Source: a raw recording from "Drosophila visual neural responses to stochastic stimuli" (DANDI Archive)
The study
The authors image neurons of the motion-detection circuit in the optic lobe of living fruit flies by two-photon microscopy during visual stimulation. They alter ion channel expression in single cell types to ask how the timing of inputs to the direction-selective T4 and T5 cells sets the speed tuning of motion detection.

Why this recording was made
It is one of many, and belongs to the control group for Tm3, an excitatory medulla input to T4; other flies carry RNAi against a channel in Tm3. This female has no manipulation listed. Tm3 axons carry GCaMP6f (grey, brighter when calcium rises; 930 nm excitation). One panel. The clip is an excerpt (raw frames 7121-7900 of 11369), 4 raw frames averaged per movie frame, about 0.31 s apart, for 59.69 s, assuming 13 Hz (the series header says 3 Hz, taken to be an error). What was shown during the clip is not stored. Frames appear already motion-corrected, so black margins and jumps can occur; 10 raw frames were moved back. Smoothing 1 px, fixed contrast, enlarged 2x. Stripes or uniform flicker are probably stray stimulus light. Scale not recorded; orientation may be rotated or mirrored.

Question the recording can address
Does fluorescence in control Tm3 axons change over this minute, and if so where and when?

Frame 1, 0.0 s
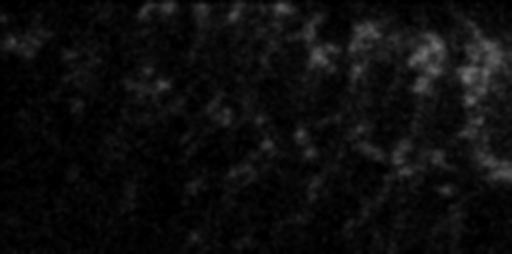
Tm3 neurons carry light-increment signals down through the medulla, and their axons appear here as patchy, beaded clusters of GCaMP6f fluorescence. From other work, photoreceptors inhibit L1 when light brightens. L1 then releases less glutamate, which normally inhibits its targets, so Tm3 depolarises; GABA acting through Rdl receptors also shapes this ON response (PMC6845231). Calcium enters Tm3 boutons and drives acetylcholine release onto T4 dendrites in medulla layer 10. T4 combines this fairly fast excitation with inputs that are offset in space and time, so the kinetics of Tm3 help set which motion directions and speeds T4 prefers. In this unmanipulated fly, the recording asks when and where axonal calcium rises and falls, giving a baseline for flies with altered channel expression.

At this moment the axons are dim overall, consistent with low calcium. The strongest signal comes from a few clumped swellings, probably boutons of neighbouring columns, with fainter beads and thin processes, likely connecting neurites, beyond them. Orientation is not recorded, so "deeper" in these notes only means farther from the row of clusters. Fluorescence is uneven between clusters, but one frame cannot separate higher calcium from more indicator, denser membrane or better focus. Only changes within the same bouton over time can reveal activity, and because the stimulus is unknown, a rise could not be assigned to a particular visual event.

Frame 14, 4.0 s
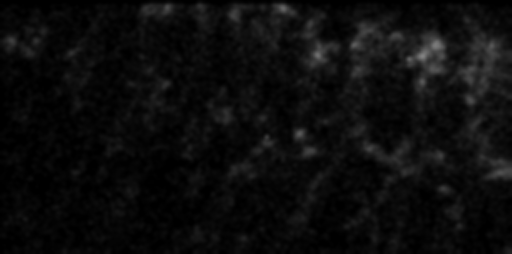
The Tm3 axons show no clear calcium event over these four seconds: the same boutons stay lit at about their starting level. Several clusters dim and brighten together, somewhat stronger near 1.2 and 3.4 s and weaker near 2.8 s, but these swings are about as large as the flicker between neighbouring frames. A shared light input could drive neighbouring columns together, but slight movement of the brain through the focal plane would do the same.

The outermost large cluster ends dimmer and less sharply beaded than it began, while its neighbour holds its level. That could mean calcium is falling in one column's terminal. However, the cluster partly recovered at 3.4 s and its outline blurred, so a small tissue shift is at least as likely. GCaMP6f typically follows calcium over tenths of a second to about a second, so weak, brief responses could still be lost in this noise.

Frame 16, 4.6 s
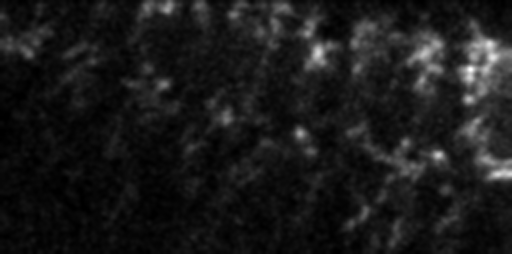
Fluorescence in the Tm3 axons now rises across the whole imaged field at once, the first change clearly larger than the earlier flicker. It builds in two steps, at 4.3 and 4.6 s. The cluster at the edge of the field roughly triples, as faint haze becomes a chain of bright boutons. The neighbouring large cluster and the arched cluster gain less, about three-quarters, while the most distant columns more than double. Beads and thin neurites deeper along the axons brighten too.

A calcium rise of this speed would suit GCaMP6f. Shared depolarisation, perhaps from a light increment relieving L1's inhibition, could open voltage-gated calcium channels in many terminals together, and the unequal gains could reflect columns viewing different parts of the scene.

Boutons also look sharper, so a small change of depth may add to the step. But structures keep the same arrangement and brighten roughly in proportion to their starting signal, which argues against stray light simply added to the image. A decay with the same boutons still in place would favour calcium further; a return to the earlier blur would favour movement.

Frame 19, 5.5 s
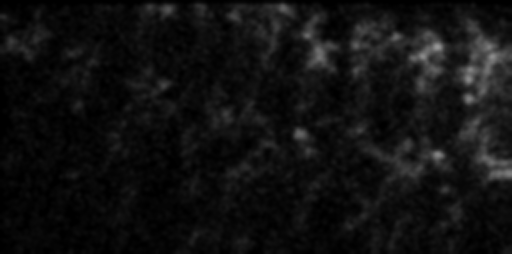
The calcium rise in the Tm3 axons now reverses within about a second, and the boutons mostly keep their arrangement as they dim. The chain of swellings in the outermost cluster, the single bright bouton deeper down and the paired processes beside it all stay recognisable, so this decay favours a real calcium transient over the movement I suspected at 4.6 s, though slight depth shifts may still contribute.

Most columns are already fading at 4.9 s, while the outermost cluster is still at or near its peak, then falls steeply by 5.2 s and further by 5.5 s. Its later peak could reflect a different part of the visual scene, but the lag is only one frame.

Probably the depolarising drive ended or adapted, calcium channels closed, and pumps and exchangers cleared calcium from the boutons; the speed suits GCaMP6f. Acetylcholine release onto T4 would then fall too, though this is not measured here.

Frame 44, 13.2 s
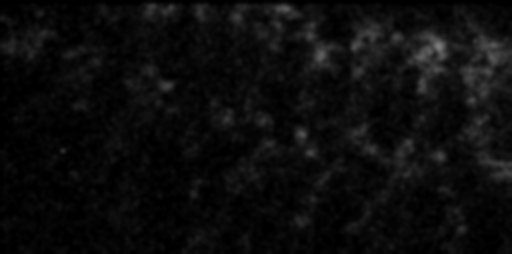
The Tm3 axons do not drop straight to rest: the distant columns are back near their starting level by about 7 s, but the outermost column stays modestly raised until about 9 s. The outermost cluster, its paired processes and the bright bouton deeper along the axons dip at 7.4 s, brighten weakly around 7.7 and again at 8.6–8.9 s, and only then settle. From about 9.5 to 13.2 s these axons hold a steady low level, with no second shared rise as large as the one at 4.6 s.

This tail lasts several seconds, longer than GCaMP6f normally needs to report a fall in calcium. Its small rebounds suggest weak continuing excitation that kept reopening calcium channels; slow clearance of residual calcium alone would give a smooth decline. From other work, Mi1, a companion ON neuron, answers a 5 s full-field flash with a brief peak and then a plateau (PMC6845231), so a lasting stimulus is one possible cause. Slight depth shifts could add to single-frame swings.

One bouton in the outermost cluster looks brighter at 12.0 s and dim again by 13.2 s, but this is within the flicker, so I would not count it as an event.

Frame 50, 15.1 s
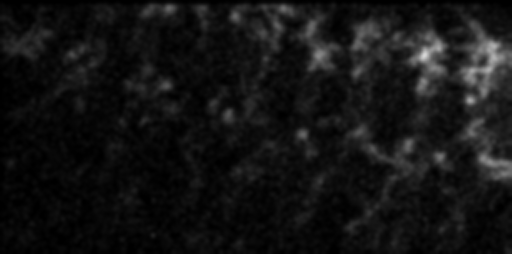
A second shared calcium rise has built in the Tm3 axons, its onset about 10 s after the first. It starts at 14.5 s and by 15.1 s has about doubled the signal of the outermost cluster and its paired processes. The large neighbour gains about three-quarters, much as it did in the first event. The most distant columns gain only about half, less than half their share of the first rise, so this event leans more toward the outermost column and its neighbour. Boutons and neurites deeper along the same axons brighten in step.

The chain of boutons is already recognisable at 14.5 s and then brightens in place, which favours calcium entry, although a slightly better plane of focus may add to it. Probably a renewed excitatory drive, such as a light increment, depolarised many terminals together, and the regional bias could reflect where in the visual field it fell. Two events are too few to show a rhythm.

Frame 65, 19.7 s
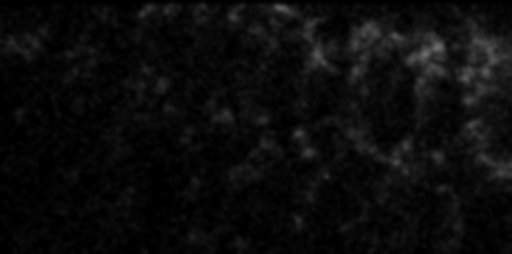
The Tm3 axons now produce two pulses of similar size before returning to rest. After 15.1 s the signal falls until 16.0–16.3 s, then climbs again to a second peak at 16.9 s. There the outermost cluster, its paired processes and the large neighbour come within a few per cent of their 15.1 s levels, and the small bouton beside the paired processes exceeds its own. Thin neurites deeper along the axons follow. A weaker rebound comes at 17.8 s, and the signal then declines through 19.1 s to resting level at 19.7 s.

GCaMP6f's own decay cannot explain renewed brightening after a second of dimming. Probably excitation came as repeated pulses within about 5 s of raised drive, each reopening calcium channels, and pumps cleared the calcium once the drive stopped. The first event's weak tail also lasted until about 5 s after its onset.

The boutons keep their arrangement through both peaks and the trough, which favours calcium over movement. By 19.7 s the clusters look less detailed, but they are also much dimmer, so a change of plane need not be involved.

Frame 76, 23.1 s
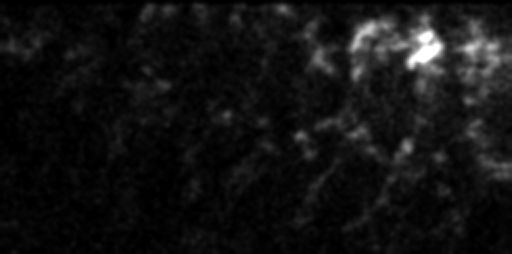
The Tm3 axons begin a third calcium rise, the most concentrated so far, now strongest in the large cluster beside the outermost one. In the earlier events the outermost cluster led, so the leading column can change from one event to the next. The neighbour's elongated bouton stays dim until 22.2 s, brightens in place at 22.5 s, holds at 22.8 s, and by 23.1 s saturates the display together with a swelling beside it, so the true peak is hidden.

The arched cluster on its inner side also starts at 22.5 s and more than doubles by 23.1 s, when the outermost cluster gains less. A deeper bouton and a thin process on the far side of the arch, dim until 22.8 s, at least double at 23.1 s. Distant columns brighten for the single frame at 22.5 s and are back at their usual level by 23.1 s. The paired processes beside the outermost cluster barely gain. A shift in depth poorly explains so steep and local a gain in a bouton already in view.

Probably strong local depolarisation opened calcium channels in a few neighbouring terminals, perhaps because a brightening fell within their part of the visual field. However, this onset comes about 8 s after the last one and looks quite different in space, so activity arising without a visual trigger cannot be excluded.

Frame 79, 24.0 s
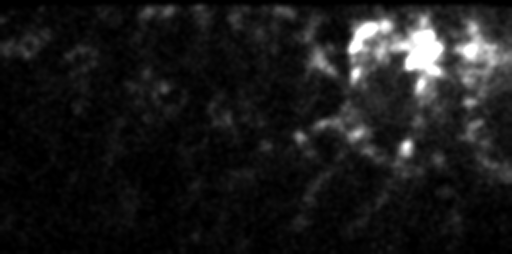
The third calcium rise in the Tm3 axons is still growing and now involves several structures around the column that led it. Since it began around 22.5 s, it has climbed for about 1.5 s. GCaMP6f itself rises much faster, so calcium is probably still entering the boutons under sustained or repeated depolarisation.

The arched cluster partly saturates by 24.0 s, and the large cluster's saturated area widens as swellings next to it and just below it brighten. The upper boutons of the outermost cluster also brighten strongly. The deeper bouton, already more than doubled at 23.1 s, holds and then doubles again at 24.0 s, in step with the other clusters, so its calcium gives no sign of arriving late. The paired processes beside the outermost cluster hardly gain, and distant columns stay near rest, so stray light across the field poorly explains the event. Drive restricted to neighbouring columns fits better.

The brain itself moves during this surge: the tissue is displaced several times from 23.4 s onward, most at 23.7 s, when several clusters also dim. I would not call that a real pause. The movement follows the onset at 22.5 s and cannot create so local a gain, but it raises the possibility that the surge accompanies the fly's own activity.

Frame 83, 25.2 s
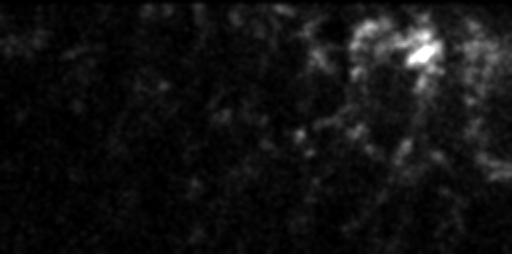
The third calcium rise in the Tm3 axons holds near its peak until 24.6 s, then collapses across the active columns by 25.2 s. The arched cluster loses most of its saturation by 24.9 s, and the outermost cluster's upper boutons and the deeper bouton dim in step. The elongated bouton that led the rise is the last still saturated; it may simply have started from a higher hidden peak, so slower clearance there cannot be inferred.

Probably the sustained drive ended around 24.6 s, so calcium channels closed and extrusion and buffering took over. A fall over about half a second is compatible with GCaMP6f and resembles the first event's decay.

The paired processes beside the outermost cluster and the small bouton next to them behave differently: quiet until 24.0 s, they brighten by about half by 24.6 s, while the surge around them is flat, and then slip back. These neurites ignored the surge, so a separate, weaker drive has probably reached them, about 10 s after the second event began. Brain movement continues to 24.6 s, and by 25.2 s the image is softer, so a depth shift may exaggerate the last step.

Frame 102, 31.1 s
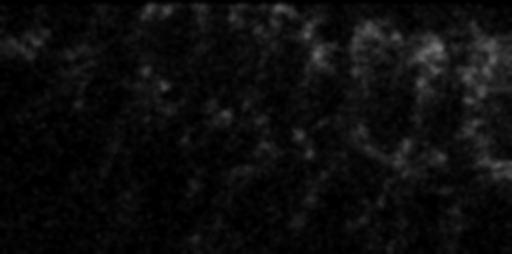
As the third rise clears from its own columns, the Tm3 axons produce a separate shared rise that peaks at 26.5 s, strongest in the outermost column. From 25.8 to 26.5 s the outermost cluster gains about 70%, its paired processes double, and the small bouton beside them and the deep neurites brighten by about 70–80%. The large neighbour's elongated bouton, still carrying calcium from its surge, is lifted again in the middle of its decay. These neurites largely ignored the third surge, so this is a different event, like the first two in where it is strongest. Probably a new pulse of excitation reopened calcium channels across the outermost column and its neighbours.

The outermost column then stays raised, with weaker pulses, until about 28.3 s and falls by 29 s. Meanwhile the elongated bouton is no longer saturated by 27.1 s and approaches rest at 29 s, as extrusion and buffering remove the remaining calcium.

A smaller rise follows at 29.8 s, mainly in the large neighbour, with the deeper bouton and the outermost cluster joining, and it fades by 31.1 s, when all columns are near rest. Distant columns change little at 26.5 s, and the boutons keep their places, so bleaching or a change of focus poorly explains these swings.

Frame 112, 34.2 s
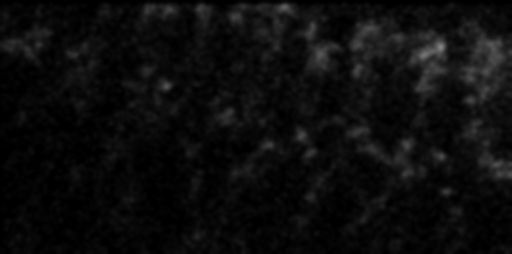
The Tm3 axons stay near resting calcium over these three seconds, with no new event. All columns brighten modestly, peaking at 32.9 s, and fall back by 33.5 s. The distant columns gain most in proportion, about half, while the outermost cluster gains about a third and its large neighbour less. That is unlike the earlier events at 15.1 and 26.5 s, which favoured the outermost column. A small depth shift would bring fine distant structures into view, although weak shared excitation could add to it.

The outermost cluster ends at resting level and less beaded, while its neighbour's elongated bouton keeps its signal. That difference might reflect slightly less tonic drive in one column, but blur explains it equally well.

The column that led the third rise stays faintly lit without reigniting, so its earlier surge was probably a discrete episode of strong drive. This quiet stretch offers a useful baseline, though unresolved weak responses remain possible.

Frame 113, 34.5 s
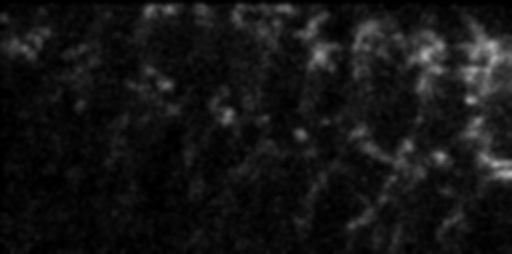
The Tm3 axons show a sudden shared calcium rise across the whole field, strongest in the outermost column, after several quiet seconds. Within one frame the outermost cluster doubles as its faint haze becomes a network of bright boutons, and the paired processes below it gain about 2.5-fold. The small bouton beside those processes and the one at the cluster's inner edge more than double without changing place. The large neighbour, the arched cluster and the distant columns gain about 40–70%. Such a broad, simultaneous step suits channels opened by shared depolarisation.

Depth movement may contribute: the neighbour's elongated bouton looks rounder and thin deep neurites come into view. However, most structures keep their arrangement and brighten in proportion, so movement alone is a weak explanation. A decay with these boutons still in place would strengthen the calcium reading.

Rises that include the paired processes have now started near 4.3, 14.5, 24.3 and 34.5 s, about 10 s apart. Only the surge led by the large neighbour at 22.5 s falls outside this spacing. A recurring visual drive would explain it, but the stimulus record is missing.

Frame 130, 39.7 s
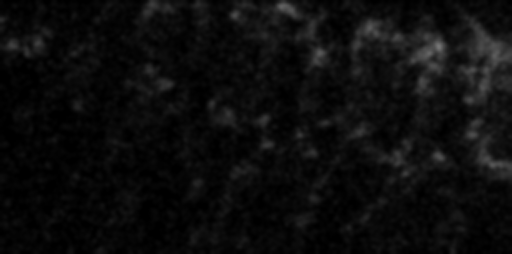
The Tm3 axons lose most of this rise within about a second, then brighten twice more before they fall back to rest together at 39.7 s. By 35.4 s the outermost cluster's boutons, the bouton beside the paired processes and the large neighbour have all dimmed almost in place, as expected if the drive stopped and pumps cleared calcium. Distant columns dim in step, so the input was probably broadly shared.

The second pulse, at 36.9–37.2 s, is shared but proportionally strongest in the cluster on the inner side of the arch, which doubles, and in the paired processes. The third, from 38.5 to 39.1 s, again includes all columns, with the outermost cluster and its paired processes gaining most. Between pulses the signal approaches rest at 36.6 s and falls partway at 37.8 s, so weak repeated excitation probably reopened calcium channels each time.

All of this activity fits within about 5 s of the onset at 34.5 s, as in the earlier shared episodes, and then stops within about half a second. That abrupt common ending suggests an input switched off. Detail is lost at the same moment, with the deep neurites fading, so a slight change of plane may exaggerate the last step.

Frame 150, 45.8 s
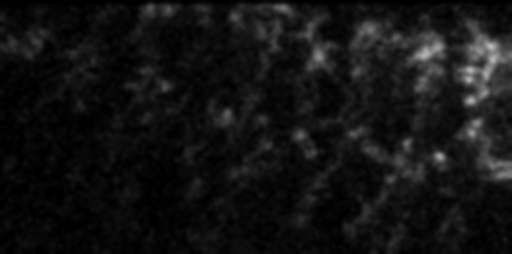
The Tm3 axons stay near resting calcium for about four seconds, then build another shared rise in steps. A first pulse begins at 44.3 s, peaks at 44.6 s and dips by 45.2 s. It includes the outermost cluster, the large neighbour, the arched cluster and, more weakly, the distant columns. A second, larger step follows at 45.8 s, strongest in the outermost cluster, which ends at about twice its resting signal. The small bouton at that cluster's inner edge is already distinct at 42.8 s and then brightens in place, which favours calcium entry over movement. The neighbour gains moderately, the arched cluster rises no further than at 44.6 s, and distant columns do not follow the second step fully.

Boutons and deep neurites also look sharper by 45.8 s, so a better plane of focus may add to the gain. Still, the bias toward the outermost column makes stray light across the whole field a weak explanation. Probably renewed excitatory drive is arriving in pulses and opening calcium channels most strongly there.

This onset comes about 10 s after the shared rise at 34.5 s and continues the spacing seen at 4.3, 14.5 and 24.3 s. A recurring stimulus is therefore likely, though it cannot be identified.

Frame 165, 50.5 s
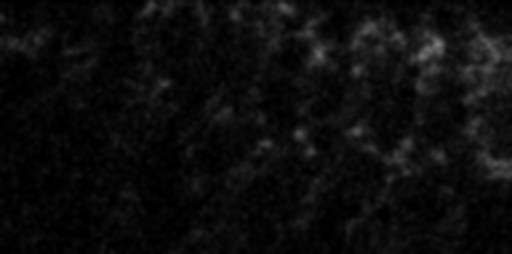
The Tm3 axons go through a train of calcium pulses and then fall back to resting level. After 45.8 s the signal dips and rebounds at 46.5 s, mainly in the outermost cluster, its paired processes and the deeper boutons, then sinks by 47.4 s. The strongest pulse builds at 48.0 s and peaks at 48.3 s. The outermost cluster then more than doubles its 47.4 s level, and the paired processes nearly quadruple, reaching their highest level so far. The large neighbour and arched cluster also gain 70–100%, and even the distant columns nearly double from their trough, though from a low level. Probably each pulse of excitation reopened calcium channels, so these terminals can respond again within a second or two.

A shoulder at 48.9 s delays the decline, with the deeper boutons brightening again. By 49.8 s all columns are near rest and the boutons remain recognisable, as expected if pumps cleared calcium. Nothing further happens by 50.5 s.

From the first pulse at 44.3 s to the fall at 49.5–49.8 s, this episode lasts about 5 s, like the preceding ones. The pulses within an episode vary, but the episodes recur about every 10 s. That fits a repeating visual drive with internal structure, although the stimulus is unknown.

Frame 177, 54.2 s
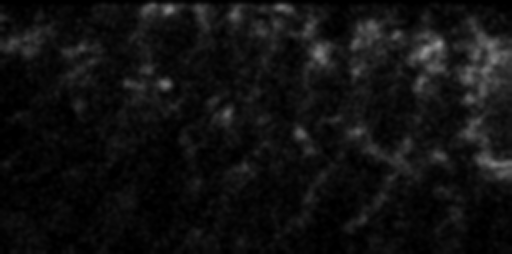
The Tm3 axons show weak shared activity, and this time the most distant columns change most. From 51.4 s a small rise reaches its first peak at 51.7–52.0 s, dips at 52.6 s and returns at 52.9 s. The outermost cluster gains about 40–50% at each peak, well below its pulses at 45.8 and 48.3 s, and the large neighbour less. The distant columns rise about 70%, one isolated bouton there about doubles, and both stay raised through 54.2 s instead of following each dip fully.

A sustained gain in columns that took little part in the last few local events could mean a modest increase in their tonic excitation. A slight change of plane fits equally well, because fine structure in those columns becomes distinct and stays so, while the clusters rise and fall. The small bouton beside the paired processes joins the 52.9 s peak and then fades in place, so a weak pulse of excitation may have admitted a little calcium there.

This activity starts about 7 s after the episode that began at 44.3 s, outside the 10 s spacing, so I would count it only as a possible weak event.

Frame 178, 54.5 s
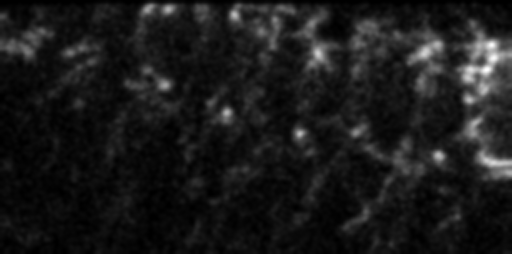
The Tm3 axons begin another abrupt calcium rise across the whole field, about 10 s after the episode that began at 44.3 s. Within one frame the outermost cluster and its paired processes double, and the small bouton beside them more than doubles, all almost in place. The gain is not confined to that column. The distant columns and the cluster on the inner side of the arch gain 60–75%, the large neighbour about 40% and the arched cluster about 30%. The distant columns reach their highest level so far, so in breadth this rise resembles those at 4.6 and 34.5 s. Probably a fresh pulse of excitation depolarised many columns together, with the outermost column responding most strongly in absolute terms.

Structures brighten roughly in proportion to their own signal and the gaps between them gain little, which argues against stray light laid over the field. Sharper imaging adds to the step: the small bouton turns from a smear into a compact spot, and distant clusters gain detail. Focus could therefore account for part of the gain, especially in the distant columns. Whether these boutons dim while staying sharp will be the test.

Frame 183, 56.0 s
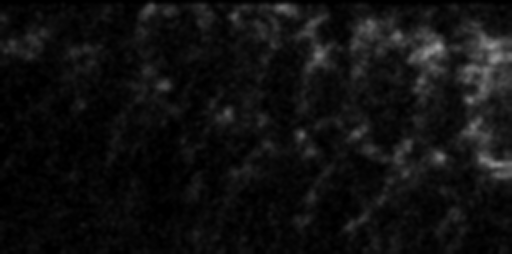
The calcium rise holds its peak from 54.5 to 54.8 s and then falls in two steps, largely passing the test I set. The outermost cluster loses nearly half its gain by 55.1 s. A second, weaker pulse at 55.4 s then lifts the outermost cluster, its paired processes, the small bouton beside them and the large neighbour together, before all decline through 56.0 s. At 55.7 s the chain of boutons, including the compact one at its inner edge, is again well resolved yet below its peak, so falling calcium explains this better than lost focus. Probably the first excitatory pulse ended and pumps and exchangers began to clear the boutons, and a renewed input briefly reopened calcium channels.

The distant columns lose most of their gain by 55.1 s, barely join the second pulse, and approach rest at 56.0 s. The outermost column does not: it is still raised by about half. The first pulse was thus widely shared, while the continuing drive is concentrated in the outermost column and its neighbours. Nearly all boutons soften at 56.0 s, so a small change of plane may exaggerate that last step.

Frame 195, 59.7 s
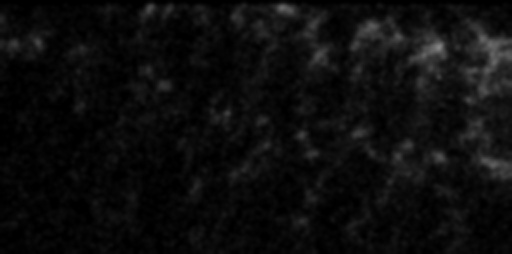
The outermost column of Tm3 axons stays above rest for several seconds after the last rise, then falls at the very end. From 56.3 to 57.8 s the outermost cluster and its paired processes hold a plateau about 60–80% above their resting level, with small gains at 57.2 s in the large neighbour and a deeper bouton. From 58.2 to 59.4 s they settle lower but remain raised. The distant columns are already near rest, so this sustained signal is local. Weak continuing excitation could maintain it longer than GCaMP6f's own decay would.

At 59.7 s all these structures dim together within one frame, the outermost cluster by a fifth and the paired processes by nearly a third. This comes about 5 s after the onset at 54.5 s, the same interval at which earlier episodes ended, so an input switching off is likely. Deep neurites also lose detail, and a change of plane may contribute.

Over this minute, control Tm3 axons do change: episodes about 5 s long recur roughly every 10 s, usually strongest in the outermost column. One stronger surge at 22.5 s, led by its neighbour, falls outside that spacing. The regularity fits a repeated visual drive, but without the stimulus record the trigger remains unknown.

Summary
Tm3 neurons carry light-increment signals to T4. From other work, brightening relieves inhibition of Tm3, through glutamate and GABA receptors (PMC6845231), calcium enters the axon terminals and acetylcholine is released. Here the boutons glow dimly between episodes of raised GCaMP6f signal. Six episodes start near 4.3, 14.5, 24.3, 34.5, 44.3 and 54.5 s, about 10 s apart, and each ends about 5 s later. Most contain several pulses, for example at 15.1 and 16.9 s, at 26.5 s, and at 45.8, 46.5 and 48.3 s. The outermost column is usually strongest, but the rises at 4.6, 34.5 and 54.5 s include the whole field. A different, stronger surge starts at 22.5 s in the large neighbour and the arched cluster, holds until 24.6 s and collapses by 25.2 s, with a tail to about 29 s. By 59.7 s the axons are again near resting signal, and the resting level does not drift over the minute, so bleaching is not evident. Probably pulses of excitation open calcium channels and extrusion restores resting calcium; small depth shifts may alter some single-frame steps.

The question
Fluorescence in control Tm3 axons does change. The local surge of 22.5–25.2 s is the largest: boutons already in view brighten to saturation, while distant columns stay near rest after one brief flicker at onset. The brain moves during it, from 23.4 s to 24.6 s, after its onset. The shared episodes are supported by boutons brightening and dimming in place and by their regular spacing, clearest in the paired processes beside the outermost cluster. Another control fly imaged the same way also shows episodes of about 5 s every 10 s or so across its field, a third shows a weaker tendency, and one shows none. A weak gain mainly in distant columns at 51.4–54.2 s is ambiguous, because focus also sharpens. Amplitudes are unreliable where the display saturates, times depend on the assumed 13 Hz, and without the stimulus record no rise can be assigned a cause.

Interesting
First, the shared episodes recur about every 10 s. A repeated visual stimulus lasting about 5 s would explain this and the abrupt endings. I am fairly confident of the spacing, from six cycles, but not of its cause; aligning the trace with the stimulus record would test it.

Second, the surge at 22.5 s breaks both the timing and the usual order of columns. The paired processes beside the outermost cluster ignore it until about 24.3 s, when the regular episode begins. It could be local visual input, or activity tied to the fly's own movement, since the brain shifts soon afterwards. Confidence in the switch is high, in the cause low; receptive-field mapping and tracking of the fly's movements would help.

Third, columns differ within one episode: after 54.5 s the distant columns return to rest within about two seconds, while the outermost column stays raised until nearly 59.7 s. Local continuing drive could explain this better than GCaMP6f kinetics. Confidence is moderate because focus may shift; repeated identical flashes with a calcium-insensitive reference would test it.

